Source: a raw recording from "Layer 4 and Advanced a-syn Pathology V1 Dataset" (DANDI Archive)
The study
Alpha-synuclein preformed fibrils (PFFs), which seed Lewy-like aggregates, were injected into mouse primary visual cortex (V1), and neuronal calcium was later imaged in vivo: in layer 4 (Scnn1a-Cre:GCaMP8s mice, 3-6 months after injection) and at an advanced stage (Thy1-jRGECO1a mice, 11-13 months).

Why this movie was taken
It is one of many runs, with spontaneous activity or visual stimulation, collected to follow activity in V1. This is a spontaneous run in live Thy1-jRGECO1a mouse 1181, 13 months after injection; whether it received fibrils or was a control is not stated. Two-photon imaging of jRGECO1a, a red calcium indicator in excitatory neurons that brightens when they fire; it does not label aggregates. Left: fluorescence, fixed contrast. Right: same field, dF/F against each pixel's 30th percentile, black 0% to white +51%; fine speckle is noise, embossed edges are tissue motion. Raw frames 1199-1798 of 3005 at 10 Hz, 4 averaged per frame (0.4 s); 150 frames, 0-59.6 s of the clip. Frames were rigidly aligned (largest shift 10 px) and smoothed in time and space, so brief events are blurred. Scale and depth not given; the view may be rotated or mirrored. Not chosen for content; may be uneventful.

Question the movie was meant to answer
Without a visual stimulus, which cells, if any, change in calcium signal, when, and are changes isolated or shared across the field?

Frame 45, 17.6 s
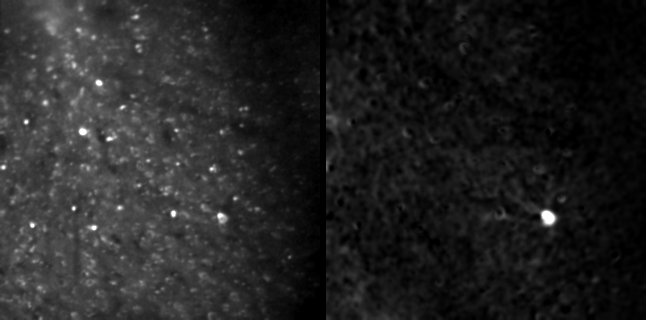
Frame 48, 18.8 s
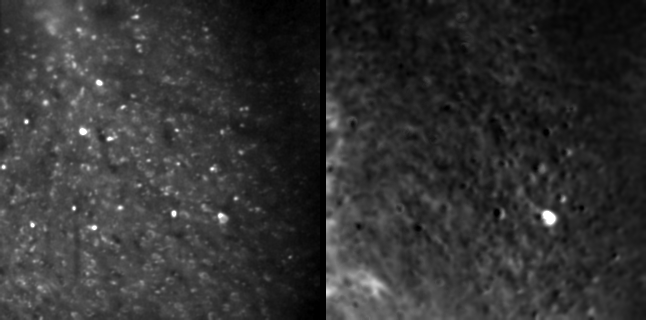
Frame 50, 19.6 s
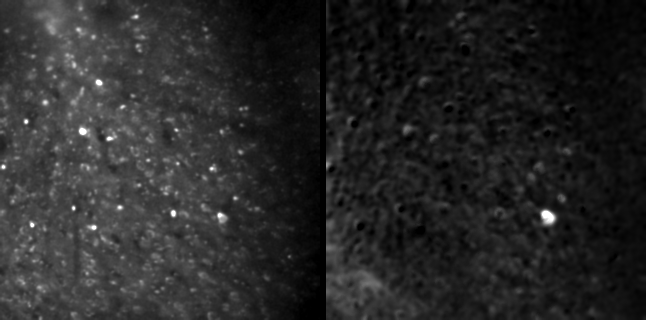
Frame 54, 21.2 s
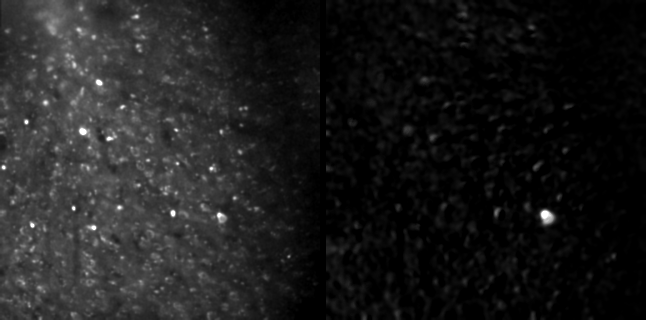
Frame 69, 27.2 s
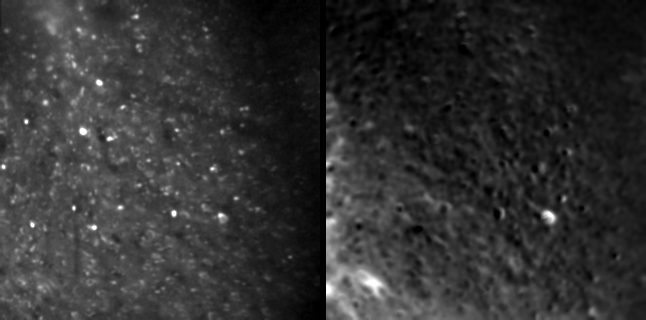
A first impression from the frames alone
One neuron switches to a high-calcium state within about 1.5 s and has not returned to rest 45 s later. Frames: the soma is inconspicuous in raw fluorescence at 13.6 s, partly bright at 15.2 s and at the display ceiling with converging thin processes by 16.8-17.6 s. It then declines slowly and, per the notes, still holds about a third of its rise at the end. Established knowledge: jRGECO1a decays in a fraction of a second after a brief burst, so one burst cannot explain this. Inference: a fast rise with a tens-of-seconds decline could be a persistent firing state that wanes, failing calcium extrusion, or early injury. Nearby bodies also shift at 15.2 s, so a lasting axial step bringing a bright soma into plane still needs excluding.

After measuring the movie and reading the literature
One neuron's calcium stays high for 45 seconds
In a mouse imaged 13 months into a protein-aggregate (alpha-synuclein fibril) study, one visual-cortex neuron brightened within about 1.5 seconds and was still about a third as raised 45 seconds later; continued firing is the likeliest reason, but no recording of its firing exists to test that.

Tests that could not be run come first: no spikes, no raw 10 Hz frames, no frames after 59.6 s, no z-stack and no injection group. Mechanism and disease link are therefore untested; what is seen is a long calcium rise in one cell.

That rise is solid. A soma on the dim side of the field is steady for 14 s, reaches a dF/F of 1.5 by 16 s, and is at 0.54, a third of its peak, when the clip stops. None of 504 other bodies steps with it, nor any of 89 neighbours after registration. Surrounding texture is unchanged, while a real defocus at 36-38 s lowers the texture match to 0.944 and dims the cell. Averaging can blur the onset but cannot make 45 s of brightness. At onset 1 of 4 traced processes lights beyond chance; the other three do not.

The decline is uneven. Its time constant lengthens from 17 to 85 s by 28-33 s and is 9 s in the last 5 s; the difference exceeds bootstrap error, and no neighbour changes like the cell in that final drop. One passive clearance does not easily give that order. A second neuron in the field drops within 2 s after a brief rise and later holds a plateau of about 8 s to the end of the clip, and the published half-decay of the indicator in Thy1 mice is 110-180 ms. I favour sustained, waning firing, about 60%.

Measurements against this: the re-rise at 45-49 s is only 8.4% of the signal when neighbours vary up to 6.9% upward and 8.4% downward, and the cell's signal correlates 0.50 with texture match after 20 s, so focus may shape the ripple. The clear branch lost over half its signal by 20-26 s while the soma kept about 80%, which slow somatic clearance (27%) also predicts. A second process near 49-55 s is above chance (0 of 400 in the window, 2 of 400 in any window), but that it belongs to this cell is only geometry.

The scan of five other movies found one more case, in mouse 1229: up 42% by 22.8-23.2 s, before the large motion, and still up 57% at the end, with 75 neighbours at most 10% in the same direction. Texture match there sinks to 0.92 late. Four movies have none.

The nearest result I opened is prolonged CA3 events of a few seconds in awake mice (PMC8387150); fibril-seeded S1 showed unaltered decay (PMC8643497). What remains new is the duration, in two cells of two mice.

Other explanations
1. Slow calcium clearance or overload after one strong burst: about 27%. For: long tail; soma outlasts the branch. Against: 9 s time constant at the end after 85 s earlier. Mixture with firing not excluded. Needs spikes or raw-rate data: not available.

2. Early injury or photodamage: about 7%. For: long event in an aged, possibly fibril-injected brain. Against: the rise had fallen by two thirds by clip end and soma shape is kept. Later fate not testable.

3. Axial shift as the cause of the step: under 3%. Against: 0 of 504 bodies, 0 of 89 registered neighbours; the real defocus dims the cell. Small focus changes may still modulate the later trace. A z-stack is missing.

4. Display, projection, averaging or excerpt artefact: under 2% for the event. Four-frame averaging and 1-2-1 smoothing can lengthen the rise by about 1 s and hide bursts, but cannot make a 45-s rise. The dF/F percentile affects only the right panel; I measured the left. Excerpting does hide the return to rest and any earlier events.

5. Non-neuronal cell: about 1%. Thy1 is neuronal (established knowledge).

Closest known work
Nearest opened: PMC8387150 (passages read): large prolonged calcium events in single CA3 neurons of awake mice with a red indicator, FWHM 2.3 s on average, over 30 spikes in 3 s. Same: prolonged in vivo somatic rise read as a spike train. Differs: hippocampus, much shorter. Left as new: a lone V1 neuron raised for 45 s, seen once here and once, flat, in another mouse.
PMC8643497 (passages read): fibril-seeded mice, S1, GCaMP6s; larger transients, decay unaltered; no such state in the passages read. It discusses slower decay in an overexpressing mouse (not opened).
PMC6181368 (passages read): half-decay 110-180 ms; lysosomal accumulation, which may explain the steady bright cap on this soma.
PMC11630621 (passages read): layer 2/3 plateau potentials with firing for seconds, rat slice with muscarine; a possible mechanism.
PMC4689513 (opened): synopsis of firing for up to minutes in accessory olfactory bulb mitral cells; same duration class, other cell.
PMC11452489 (passages read): plateau depolarisations and calcium signals in culture; much shorter.
PMC8651654 (one passage): aberrant activity in Alzheimer-model cortex; only one passage matched, none on a long single event.

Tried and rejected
Axial step as the cause: rejected. Single exponential decline: fits gave tau 30 s, 9 s plus an offset, or 58 s over all quiet segments. Neuropil contamination: ring moved 244 to 265 units around onset while the cell rose by about 560. My earlier 'several processes light with it': withdrawn, 1 of 4 passes. My earlier re-rise from 115 to 154 units (one integrated trace): downgraded after the neighbour test. Finding the cell in the other 1181 runs: different field. Main-movie scan peaks at 34-39 s are the defocus.

